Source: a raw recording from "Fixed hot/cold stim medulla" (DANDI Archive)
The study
The authors image live larval zebrafish while the water flowing past them is warmed and cooled, to ask how neurons of the medulla represent hot and cold.

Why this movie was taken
It is one of many planes recorded one after another, each during its own run of the same sequence; it was not chosen for what it shows and may be uneventful. Fish 91, 6 days old, nac -/-; Elavl3-H2B:GCaMP6s, plane index 5, aimed at the medulla; neighbouring regions may be included. The indicator is in neuronal nuclei: each small spot is a nucleus, brighter when its neuron is active. One grey panel, 0-1068 s, 171 frames, each a 6.3 s average of 15 raw frames, so fast events are blurred; 0.893 µm pixels, field about 400 µm wide. Slight smoothing, fixed contrast (gamma 0.75), no motion or bleaching correction; the focal plane may drift and orientation may be rotated or mirrored. Approximate temperatures: 24.7 °C to 31 s; cools to 19.8 by 81 s; warms to 24.2 by 108 s, 29.0 (139-167 s) and 32.3 (198-227 s); cools 312-414 s to 20.2, drifting to 18.5 by 500 s; warms to 24.2 by 549 s and 30.7 (629-670 s); cools to 26.0 (738-816 s) and 19.4 (873-928 s); warms 973-1016 s to 27.0; dips to 25.4 by 1054 s; ends at 27.4.

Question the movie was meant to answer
Does the activity of nuclei in this plane change with water temperature, and if so which nuclei, where and when?

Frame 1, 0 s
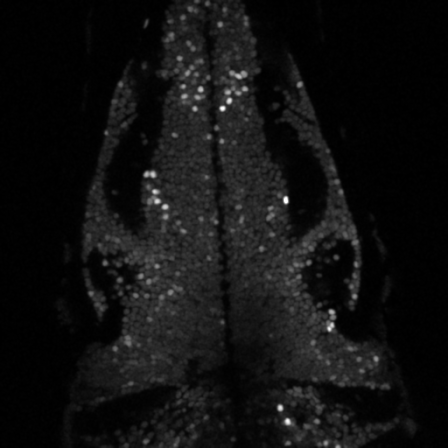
This is a larval zebrafish hindbrain: neurons packed on both sides of the midline, with the medulla probably tapering toward the spinal cord at the narrow end and the cerebellum and midbrain at the broad end. The dark lateral zones within the brain are probably neuropil, where axons and dendrites meet; they look empty because GCaMP6s is tethered to histone and reports only from nuclei. When a neuron fires, calcium enters the cell and spreads to the nucleus, so a nucleus brightens slowly and fades over seconds.

In other larval zebrafish studies, trigeminal sensory neurons detect warming and cooling of the skin and drive hindbrain cells that respond to heating, to cooling, or to the rate of change, helping shape swimming. Cooling and warming the water will test whether cells here do the same.

Now, in steady 24.7 °C water, most nuclei are dim, so most neurons are probably quiet. A minority are bright: a group on both sides of the caudal medulla, a lateral string that is fuller on one side than the other, and scattered cells rostrally. These may be tonically active or simply rich in indicator; a single frame cannot tell, nor show whether temperature drives them. The first cooling is the first test.

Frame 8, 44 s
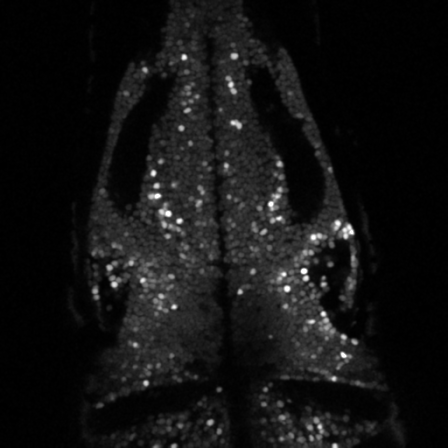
Cooling has just begun, and neurons around the rostral lateral neuropil pocket on one side are becoming more active. Between 31 and 38 s, nuclei along the pocket's caudal and outer rim and in the tissue just rostral to it brighten together, and they are stronger still at 44 s. The plane is nearly steady over those seconds, so this is probably real calcium entry. The opposite side changes less. These cells may receive cold-driven trigeminal input, but a swim attempt or spontaneous activity could also recruit them; repeated cooling will help tell.

Cooling may have hastened a rise rather than started one. The region around the responding pocket was already brightening between 19 and 31 s, in steady water, at a little over half the later rate, and two bright nuclei medial to it were among the cells doing so.

Earlier differences are weaker evidence. From 0 to 25 s the focal plane shifted, changing the neuropil outlines and replacing part of the caudal cluster with other cells. The lateral string now appears on both sides, so its earlier asymmetry was probably partly a matter of plane.

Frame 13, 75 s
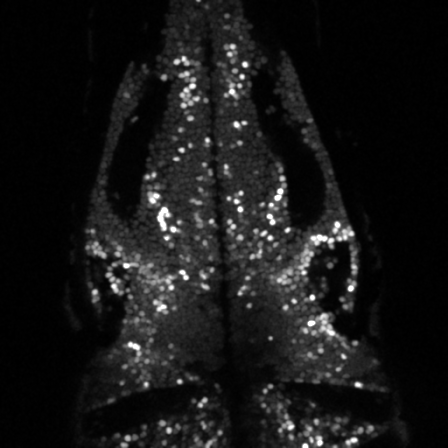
Cooling is now accompanied by activity on both sides of the medulla. The cells around the rostral lateral pocket stay active, and from about 57 to 69 s, while tissue outlines barely move, paired groups beside the midline in the caudal medulla brighten progressively, as do the strings along the medial edge of the long neuropil zones. More medial neurons join from about 63 s. The opposite pocket region strengthens too, so the one-sidedness noted at 44 s was at least partly a matter of timing.

The response is not confined to the medulla. Midbrain neurons brighten over the same seconds, proportionally as much as the hindbrain does, while most of the medial cerebellum stays dim. Cold-related input is therefore probably reaching wide circuits, perhaps including premotor cells, though arousal or swimming could do the same. Slow nuclear calcium makes the order of firing uncertain, and one cooling cannot separate low temperature from falling temperature. One of the two bright nuclei medial to the pocket dims by 50 s, against a sustained cold response in that cell.

The focal plane drifts slightly between 69 and 75 s, so nuclei that first appear at 75 s are weaker evidence.

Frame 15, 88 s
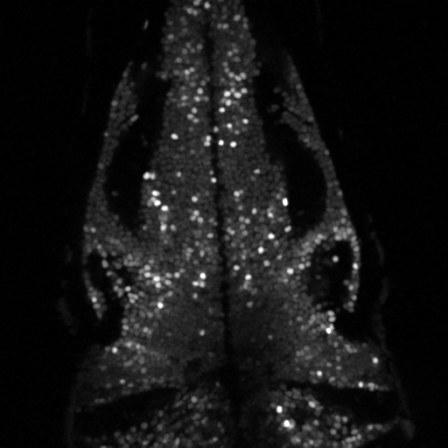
The cold-associated activity is probably subsiding as cooling gives way to warming at about 81 s. The cells around both rostral lateral pockets are slightly dimmer by 82 s and much dimmer by 88 s. On the caudal rim of the fuller pocket, nuclei can still be made out but are faint, while scattered medial neurons nearby stay bright, so the loss is not a general dimming. The strings along the long neuropil zones thin out too. At 88 s the water is still well below its starting temperature, so a real decline would favour neurons driven by falling temperature, or ones that adapt, over neurons tracking absolute cold.

The evidence is weak, though, because the focal plane shifts again: one pocket changes shape and different cells come into view. The many nuclei now bright toward the spinal end could be early warming-activated neurons, but they are just as likely newly imaged cells. Later warming and cooling must decide.

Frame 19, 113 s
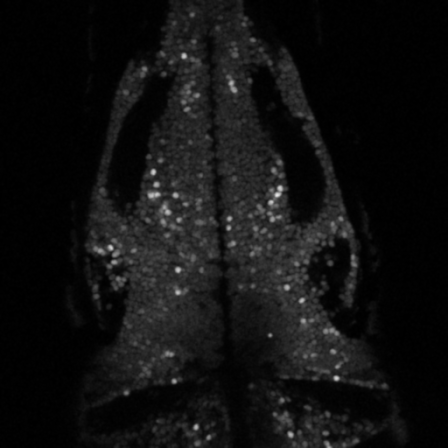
Many medullary neurons fall quiet as the water warms back toward 24 °C. From 88 to 101 s, recognizable nuclei scattered through the medial hindbrain and caudal medulla dim together while the tissue outlines hold nearly steady, so this is probably calcium being cleared after firing drops. The caudal cells fade too, which weakens the 88 s suggestion that they were warming-activated, unless they respond only briefly. They could equally have fired in a short burst tied to swimming or to the switch from cooling to warming.

The decline is selective. Cells along the medial edge of one long neuropil zone dim less, and several neurons in the lateral pocket on that same side brighten at 101-107 s while the opposite pocket shows no matching rise. They are candidates for a warming response, but slight movement in depth could also reveal them.

The focal plane shifts clearly by 113 s, so neither the pocket cells' apparent fading nor the newly visible neurons along the neuropil edges can be tied to temperature.

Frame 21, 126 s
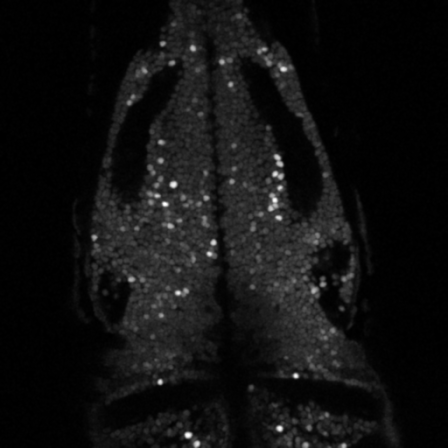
Some medullary neurons strengthen although the water is not changing: it has held near 24.3 °C since the rewarming ended at about 108 s. The clearest are the string along the medial edge of one long neuropil zone, whose nuclei keep the same arrangement from 119 to 126 s and brighten together. A few cells at the caudal end of that side's lateral strip strengthen too, as does one medial neuron on the opposite side.

With temperature steady, this cannot be a response to current warming. It may be spontaneous or arousal-related activity, a slow aftereffect of the rewarming, or cells tilting into focus. The change is not symmetrical, and several nuclei along the opposite neuropil edge dim over the same seconds, as expected if the plane is tipping. These strings also brightened during cooling, so they are not a specific sign of heat.

The pocket cells suggested as warming-responsive cannot be followed, because both pockets change shape and the caudal paramedian group is replaced by other tissue. Warming toward 29 °C, which has yet to start, will test the string.

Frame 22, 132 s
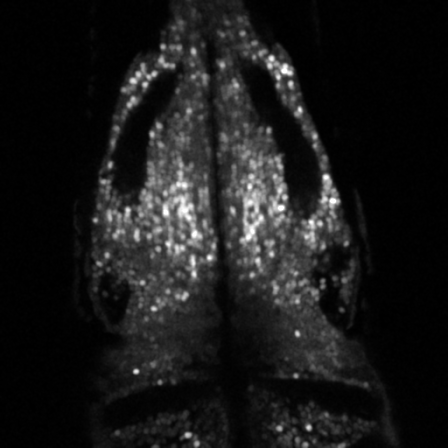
A large part of the hindbrain becomes active almost at once, in steady 24.4 °C water and before the next warming begins. Within one 6 s step, hundreds of nuclei brighten on both sides: dense longitudinal columns between the midline and the neuropil, where the average signal more than doubles, the lateral strips outside it, and cells toward the spinal end. The lateral pockets and midbrain cells largely keep their appearance, and the midbrain and most of the probable cerebellum stay dim, so this is calcium entry in hindbrain circuits rather than refocusing or general brightening.

So sudden and symmetrical a burst probably reflects a swim or struggle, with motor and arousal circuits recruited. No temperature step accompanies it, so it is probably spontaneous or set off by something the movie does not report. Medial nuclei are stretched along the body axis, consistent with movement, though smearing prevents matching every cell. In other larvae, hindbrain neurons lie in columns of cells with similar form (PMC4978520), which would give such longitudinal stripes.

The one-sided string at 126 s is now submerged in bilateral activity. How long the activity lasts will show whether it was a single bout.

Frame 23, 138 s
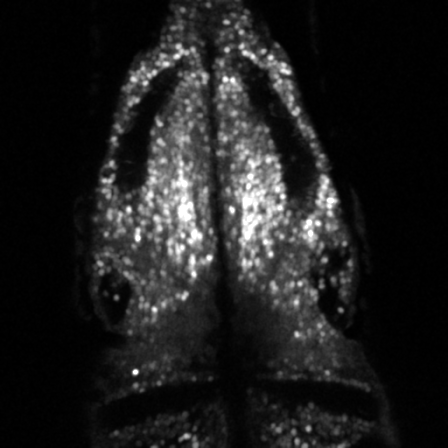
The hindbrain activity that erupted at 132 s is still building, with the water still at about 24.4 °C. The paired columns between the midline and the long neuropil zones are brighter on both sides, now about three times their level before the burst, and recognizable groups at their rostral ends strengthen in place, so calcium in these neurons is probably still rising. This need not mean continued firing. Nuclear GCaMP6s lags behind spikes, and if one struggle began partway through the previous 6 s average, its calcium signal would appear fuller now. Many column nuclei remain drawn out along the body axis, however, so the fish is probably still moving.

Neurons farther caudally, toward the spinal end, also brighten on both sides, as if recruitment were spreading along the medulla. That spread is less secure: the caudal neuropil outlines narrow and one lateral pocket changes shape, so the fish lies at a slightly different depth, exposing other cells.

Most of the probable cerebellum stays dim, so the response remains concentrated in the hindbrain. Because the burst arose at constant temperature, a bout of movement explains it better than heat drive.

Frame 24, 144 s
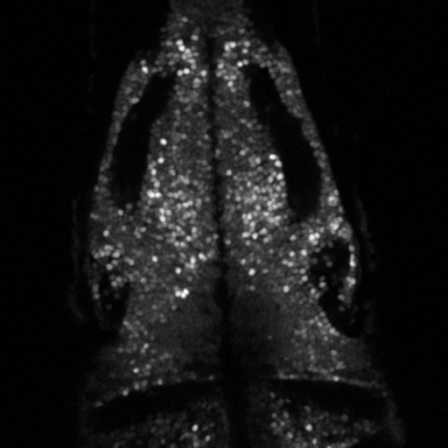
Most of the hindbrain burst has ended as warming is only beginning, with the water near 25 °C. The dense paired columns no longer glow as a mass, and the lateral strips and the tissue between midline and neuropil are dimmer on both sides. A burst that started and largely finished at constant temperature favours a brief swim or struggle over sustained thermal drive in these neurons.

Part of the loss is a change of depth: the neuropil zones and both lateral pockets have new outlines. Much of it can still be real, because a nuclear calcium indicator can lose half its signal within a few seconds (about 2 s for nuclear GCaMP3 in cultured neurons, PMC4244806; H2B-GCaMP6s may be slower). The nuclei are now round, so the movement has probably stopped.

Scattered neurons stay bright in the rostral half of the columns, along the medial neuropil edges and near the spinal end. A compact group beside the midline at the cerebellar border is also bright. These cells are probably still clearing calcium, but few can be matched across the shift.

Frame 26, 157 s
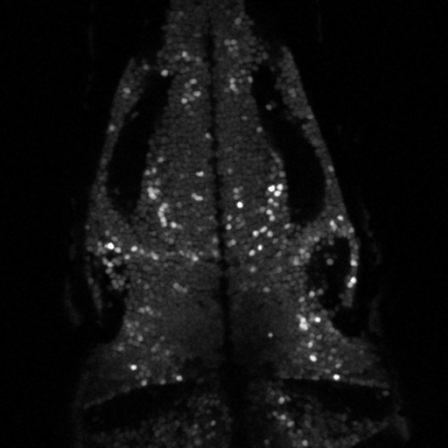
The broad burst is over, leaving a sparse set of hindbrain neurons active as the water warms through about 27 °C. By 151 s the dense columns between midline and neuropil have fallen to faint nuclei, and at 157 s they are fainter still, as expected if calcium is clearing after a brief bout. The depth also changed between 144 and 151 s, so not all of that fall is lost activity.

From 151 to 157 s, individual cells can be followed despite slight drift. A tight cluster at the medial neuropil edge, the chain running obliquely from it toward the midline, and a curved string on the opposite side all stay bright or strengthen while their neighbours dim. They are candidates for a response to rising temperature. Activity outlasting the bout, tonic firing, or the cooling-responsive strings seen earlier could equally explain them, and only a plateau can separate warming from warmth.

Cells just rostral and medial to one lateral pocket also brighten by 157 s, more than on the other side. That may be delayed recruitment in or near the cerebellum, but drift could contribute.

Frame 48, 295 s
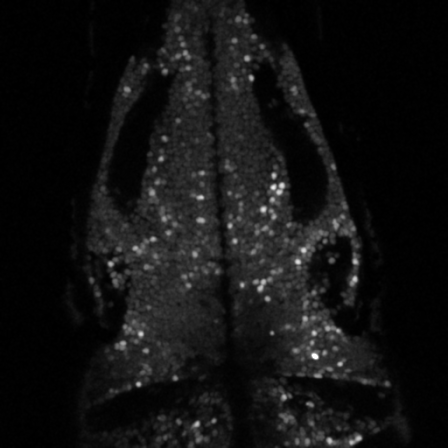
The hindbrain holds only a sparse pattern of activity through the hottest water, and that activity does not simply scale with temperature. The tight cluster at the medial neuropil edge is still bright at 182 s, slightly weaker at 201 s as the water leaves 29 °C, and bright again at 270 and 295 s near 32 °C. This fits heat drive, but tonic firing or high indicator content fits equally well. The columns as a whole are no brighter at 32 °C than at 24 °C before the burst. The oblique chain and the opposite curved string weaken slightly by 201 s, though the water is no cooler, against a simple heat code.

Neurons on the medial rim of one lateral pocket flare at about 182-188 s and are dim by 201 s. The water was steady at 29 °C, so this is probably a spontaneous event rather than a response to warming.

At 220-226 s, during warming to 32 °C, nuclei are stretched and the columns brighten modestly: the fish probably moved, with far less hindbrain recruitment than at 132 s. The depth changed too, so bright cells there cannot be matched. Once a similar depth returns at 270 s, a small paramedian group near the cerebellum is active and persists at 295 s. The coming cooling can test whether heat holds it.

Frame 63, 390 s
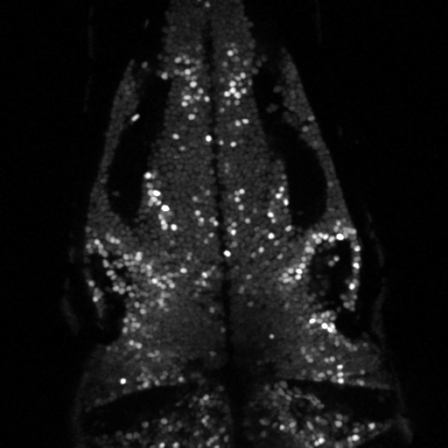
A cold-associated population is switching on again, on both sides, as the water cools from its hottest level. Cells around the lateral pockets are quiet at 327-339 s, although cooling began at 312 s. Some strengthen by 358 s, and by 377-390 s both pocket rims, the tissue just rostral to them, the strings along the medial neuropil edges and the paired caudal paramedian groups are bright. Much of this repeats the first cooling, which makes a chance swim a less likely explanation.

The delay suggests that falling temperature alone is not enough. These neurons probably need the water to approach the mid-20s, perhaps through cold-sensitive trigeminal input, though slow integration could also delay them. Depth still varies, but the similar outlines at 377 and 390 s support real recruitment.

The paramedian group near the cerebellum persists to 339 s, then changes and largely fades by 377 s, consistent with losing heat drive or focus. The tight neuropil-edge cluster stays partly active, weakening its case as heat-specific.

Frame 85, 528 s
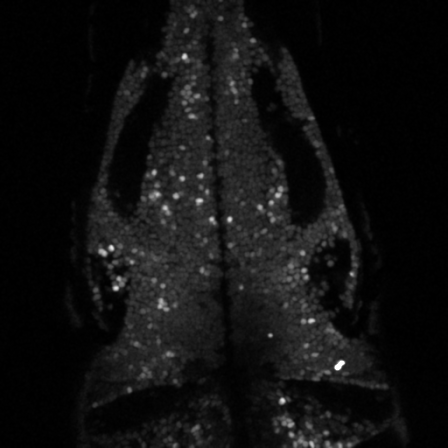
The cold-associated population reaches its widest extent near 20 °C, fades by about half while the water stays cold, then shuts down as warming begins. From 390 to 415 s, in nearly the same plane, neurons between the two pockets and medial cells along the hindbrain join the active pocket rims and neuropil-edge strings, and midbrain neurons roughly double their signal. The peak comes as fast cooling ends. By 433 s, in the same plane, activity has already declined, and by about 500 s the columns, pockets and midbrain keep only some 40-50% of their rise although the water has cooled further, to about 18.6 °C.

The response therefore looks mixed: a component tied to falling temperature, or one that adapts, plus a smaller component sustained by cold itself. The caudal paramedian group on one side holds its level, so adaptation is not uniform. Later depth drift blurs the exact sizes.

Between 503 and 528 s the outlines hold while nuclei dim on both sides, so firing has probably dropped. The water, roughly 22 °C, is no warmer than at 390 s, when these regions were active. Rising temperature may therefore suppress cold input, or the circuit may have adapted.

Some cells in one pocket stay bright, as does an elongated pair near the cerebellum, so the shutdown is selective.

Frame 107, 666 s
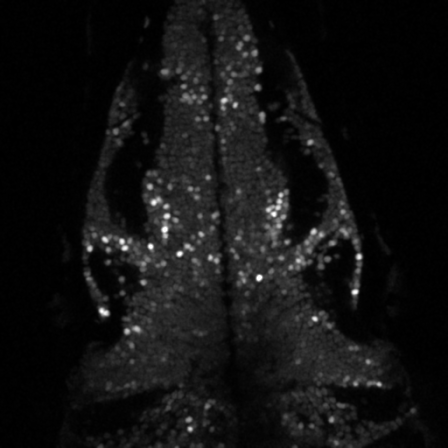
The edge strings stay active through a long hold near 24.5 °C, and the next warming brings repeated movement with only modest hindbrain recruitment. From 553 to 597 s, in a similar plane, the medial neuropil-edge strings stay bright and strengthen somewhat, and scattered medial neurons join, while temperature hardly changes. The string on one side has the same arrangement as at 119-126 s, also near 24.4 °C and at a similar depth. Tonic firing or high indicator content therefore explains it at least as well as warming.

At 641 s, with the water at about 26.5 °C, paired columns between midline and neuropil brighten by roughly a third while nuclei are drawn out along the body axis. This resembles the 132 s burst but is far weaker, and probably reflects a small swim or struggle. Nuclei are stretched again at 660 s, so the fish keeps moving as the water warms. By 666 s, near 30 °C, a tight edge cluster and the opposite string are bright, placed much as at 157 s.

Both pocket rims are bright too, so they are not exclusively cold regions, although a large depth change may expose different neurons. The elongated pair near the cerebellum stays visible from 528 to 622 s, suggesting tonic activity or high indicator content, not temperature drive.

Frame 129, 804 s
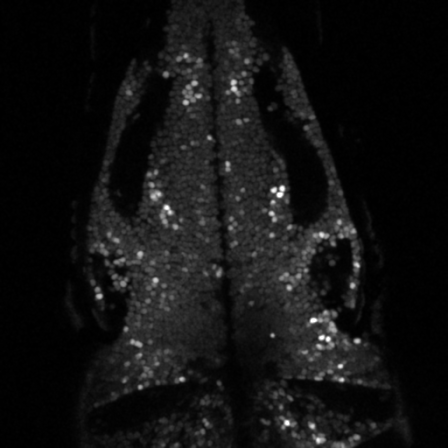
Part of the activity present on reaching the hot plateau fades while the water stays hot, and the following mild cooling re-engages the cold population only weakly. From 666 to 691 s, in a similar plane, the tight neuropil-edge cluster loses bright members although the water is still rising to 31 °C, and by 710 s it is much dimmer at constant heat. Falling heat drive cannot explain this; adaptation or calcium clearing after movement could. Scattered medial neurons flare at 710 s, so this is not uniform silencing.

Depth then changes by 735 s, still at 31 °C. A triangular trio at that edge is bright at 735 s and again at 804 s near 27 °C, so some neurons there are probably tonically active or rich in indicator rather than heat-specific. During the cooling, the rim of the fuller pocket strengthens slightly by about 798-804 s, far less than in the earlier coolings, which fits cold recruitment needing lower temperatures.

A midline cell brightens from about 748 s, is strongest near 785 s and fades by 804 s, all during one steady cooling, so temperature alone does not explain its return to quiet. Neurons at one lateral cerebellar edge strengthen from about 760 s, but the asymmetry and another slight depth shift make a thermal cause doubtful.

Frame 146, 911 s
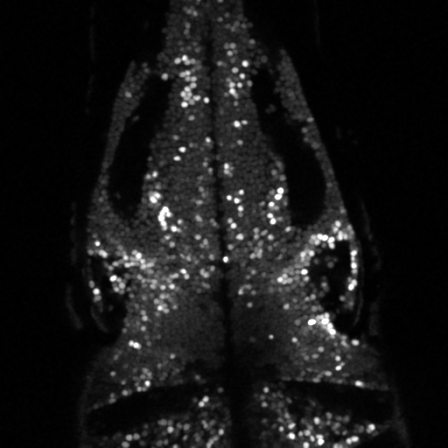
Cold recruits the same bilateral population a third time, while the water is falling. Through 867 s, as the water drifts toward 24.5 °C, the pocket rims and medial hindbrain stay subdued. Cooling resumes at about 873 s; a few pocket cells strengthen by 880 s, then by 892 and 911 s both pocket rims, the neuropil-edge strings, the caudal paramedian groups and many medial neurons brighten progressively. By 911 s, near 21 °C, the columns average about half as bright again as before.

From 873 to 911 s the outlines hold, nuclei stay round and one isolated cerebellar nucleus barely changes, so this is neither a struggle nor general brightening. Midbrain neurons brighten too, as in both earlier coolings, so brain-wide arousal may contribute.

The columns reached a similar level near 21-22 °C in all three coolings, whether these began at about 24.5 or 32 °C. Temperature itself therefore appears to set the point of recruitment, with onset in the low to mid-20s, rather than time since cooling began. The pocket rims are less consistent, since they responded at warmer water in the second cooling.

At the lateral cerebellar edge, cells bright at 804 s fade by 842 s, while neighbours nearer the pocket light up in the cold; they are probably a different group, although depth varied between.

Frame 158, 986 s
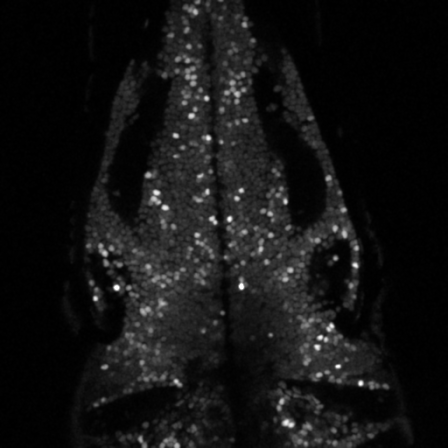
The cold-associated population holds through most of the cold, then shuts down on both sides as warming begins at about 973 s. Medial neurons between the pockets stay bright or strengthen from 911 to 949 s, while the caudal rim of the fuller pocket fades gradually from about 936 s, so those cells may adapt sooner. By 986 s, about 12 s after a still-active pattern at 974 s, the pocket margins, neuropil-edge strings and many medial cells are much dimmer.

This repeats the 503-528 s shutdown and strengthens the idea that rising temperature withdraws cold drive, or actively inhibits these cells, while the water is still cool. Midbrain cells have been partly replaced, so a depth shift exaggerates the loss, but the preserved hindbrain outlines argue that firing really fell.

The shutdown is selective: cells on the pocket's outer rim remain fairly bright, as does a paramedian neuron at the probable cerebellar border. That neuron brightened during the late cold and ignores the warming so far, so its activity may not be thermal.

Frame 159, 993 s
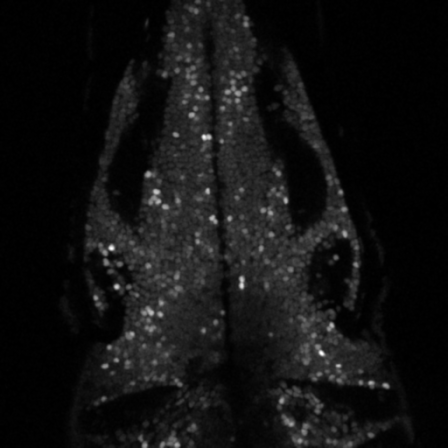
The cold-associated population keeps shutting down as the water warms through roughly 22 °C, about the temperature at which the columns were switching on during cooling. Medial neurons between the pockets and many in the caudal paramedian groups dim further on both sides while the neuropil outlines hold, as expected if firing dropped around the start of warming and nuclear calcium is still clearing. The outer rim of one pocket, which I called spared at 986 s, now fades too, so it was probably just slower. In the opposite pocket several cells stay bright and one brightens.

The tight neuropil-edge cluster and the string opposite keep their arrangement and lose less. They remain visible in cold and warmth, which fits tonic or mixed activity better than pure heat drive.

Beside the bright paramedian neuron at the cerebellar border, its faint caudal neighbour becomes equally bright, placed much like the earlier elongated pair. Calcium could be rising there, but cells at both lateral cerebellar edges are replaced and a few nuclei look stretched, so slight movement in depth may have exposed it.

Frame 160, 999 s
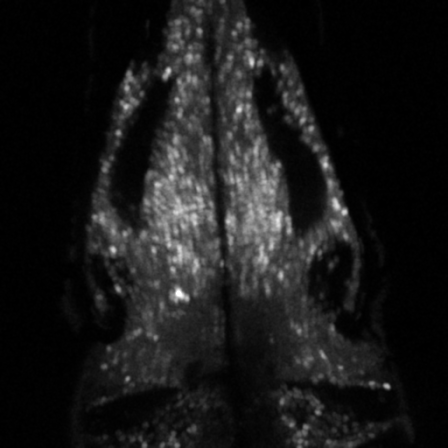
A third abrupt burst sweeps the hindbrain as the water warms quickly through roughly 23 °C. In one 6 s step, neurons in the broad columns between midline and neuropil more than double their average signal on both sides, along with the lateral strips and cells toward the spinal end. The cerebellum and midbrain gain nothing comparable, and the main outlines largely hold, so much of this is probably calcium entry.

Column nuclei are strongly drawn out along the body axis, as at 132 s and in the weaker 641 s event, which again points to a swim or struggle recruiting motor and arousal circuits. The three do not share a thermal trigger: the first began in steady 24.4 °C water, the second while warming through 26.5 °C, and this one during rapid warming after cold. Rapid warming may have provoked this bout, but it may also be spontaneous.

The burst masks the edge cluster and string. Movement in depth probably explains the paramedian pair's disappearance. The very bright group across the midline at the cerebellar border sits where a compact group was bright at 144 and 641 s, so it is probably recruited with the bouts rather than merely exposed.

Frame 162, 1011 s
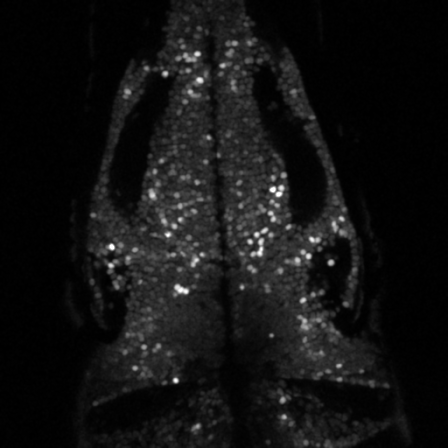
The third burst has broken up within about 12 s, as the water warms through 26 °C toward 27 °C. At 1005 s nuclei are much less drawn out, though not fully round, so the columns resolve into hundreds of separately bright neurons still full of calcium after the bout. By 1011 s nuclei are round and most of these columns and the lateral strips are dim on both sides. Depth changes a little, but such a fall is plausible for calcium clearing after firing stops, as after the first burst.

The neurons left bright form a familiar pattern: the tight neuropil-edge cluster, the oblique chain and the opposite curved string. They have a similar layout at 157 s, after the first burst and at a closely matching depth. Warmth, activity outlasting a swim, or tonic firing at this depth could each explain it.

The bright group across the midline persists with round nuclei, so it is a stable set of neurons, not a transient of movement. Cells rostral and medial to one pocket also strengthen, possibly delayed recruitment or newly exposed cells.

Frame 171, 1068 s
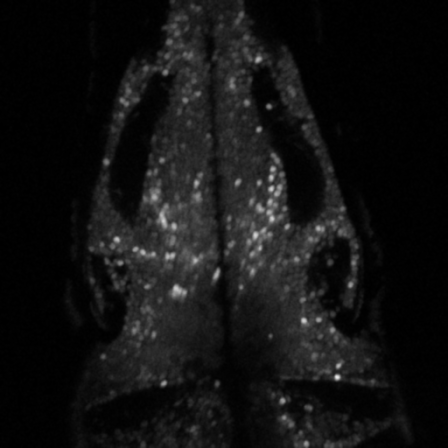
The medulla settles into its sparse edge-string pattern, interrupted by a burst on one side of the rostral hindbrain at 1037 s. On the side opposite the tight edge cluster, many nuclei between midline and pocket and in the adjoining lateral tissue light up together, nearly doubling the number of bright cells there from 1030 s, while the other side gains few. Depth shifts as it begins and may expose some of them. By 1043 s most have dimmed with the plane held steady, so a real, brief burst took place. Nuclei stay round, so any movement was slight. In paralysed larvae, one-sided hindbrain populations accompany intended turns (PMC3674334); a turn attempt is plausible here, but no behaviour is recorded.

The dip to 25.4 °C, which had just begun, does not re-engage the cold population: the pocket rims never light up together, so mild cooling is probably too weak. By 1068 s an isolated cerebellar nucleus and the neuropil outlines are back, suggesting a depth close to that at 1011 s, and the group across the midline returns. Nuclei are stretched and the columns look hazy: the fish has moved, perhaps starting another bout.

Overall, three coolings support a cold-associated bilateral population; heat-specific neurons remain unproven because warmth, swimming and tonic activity overlap.

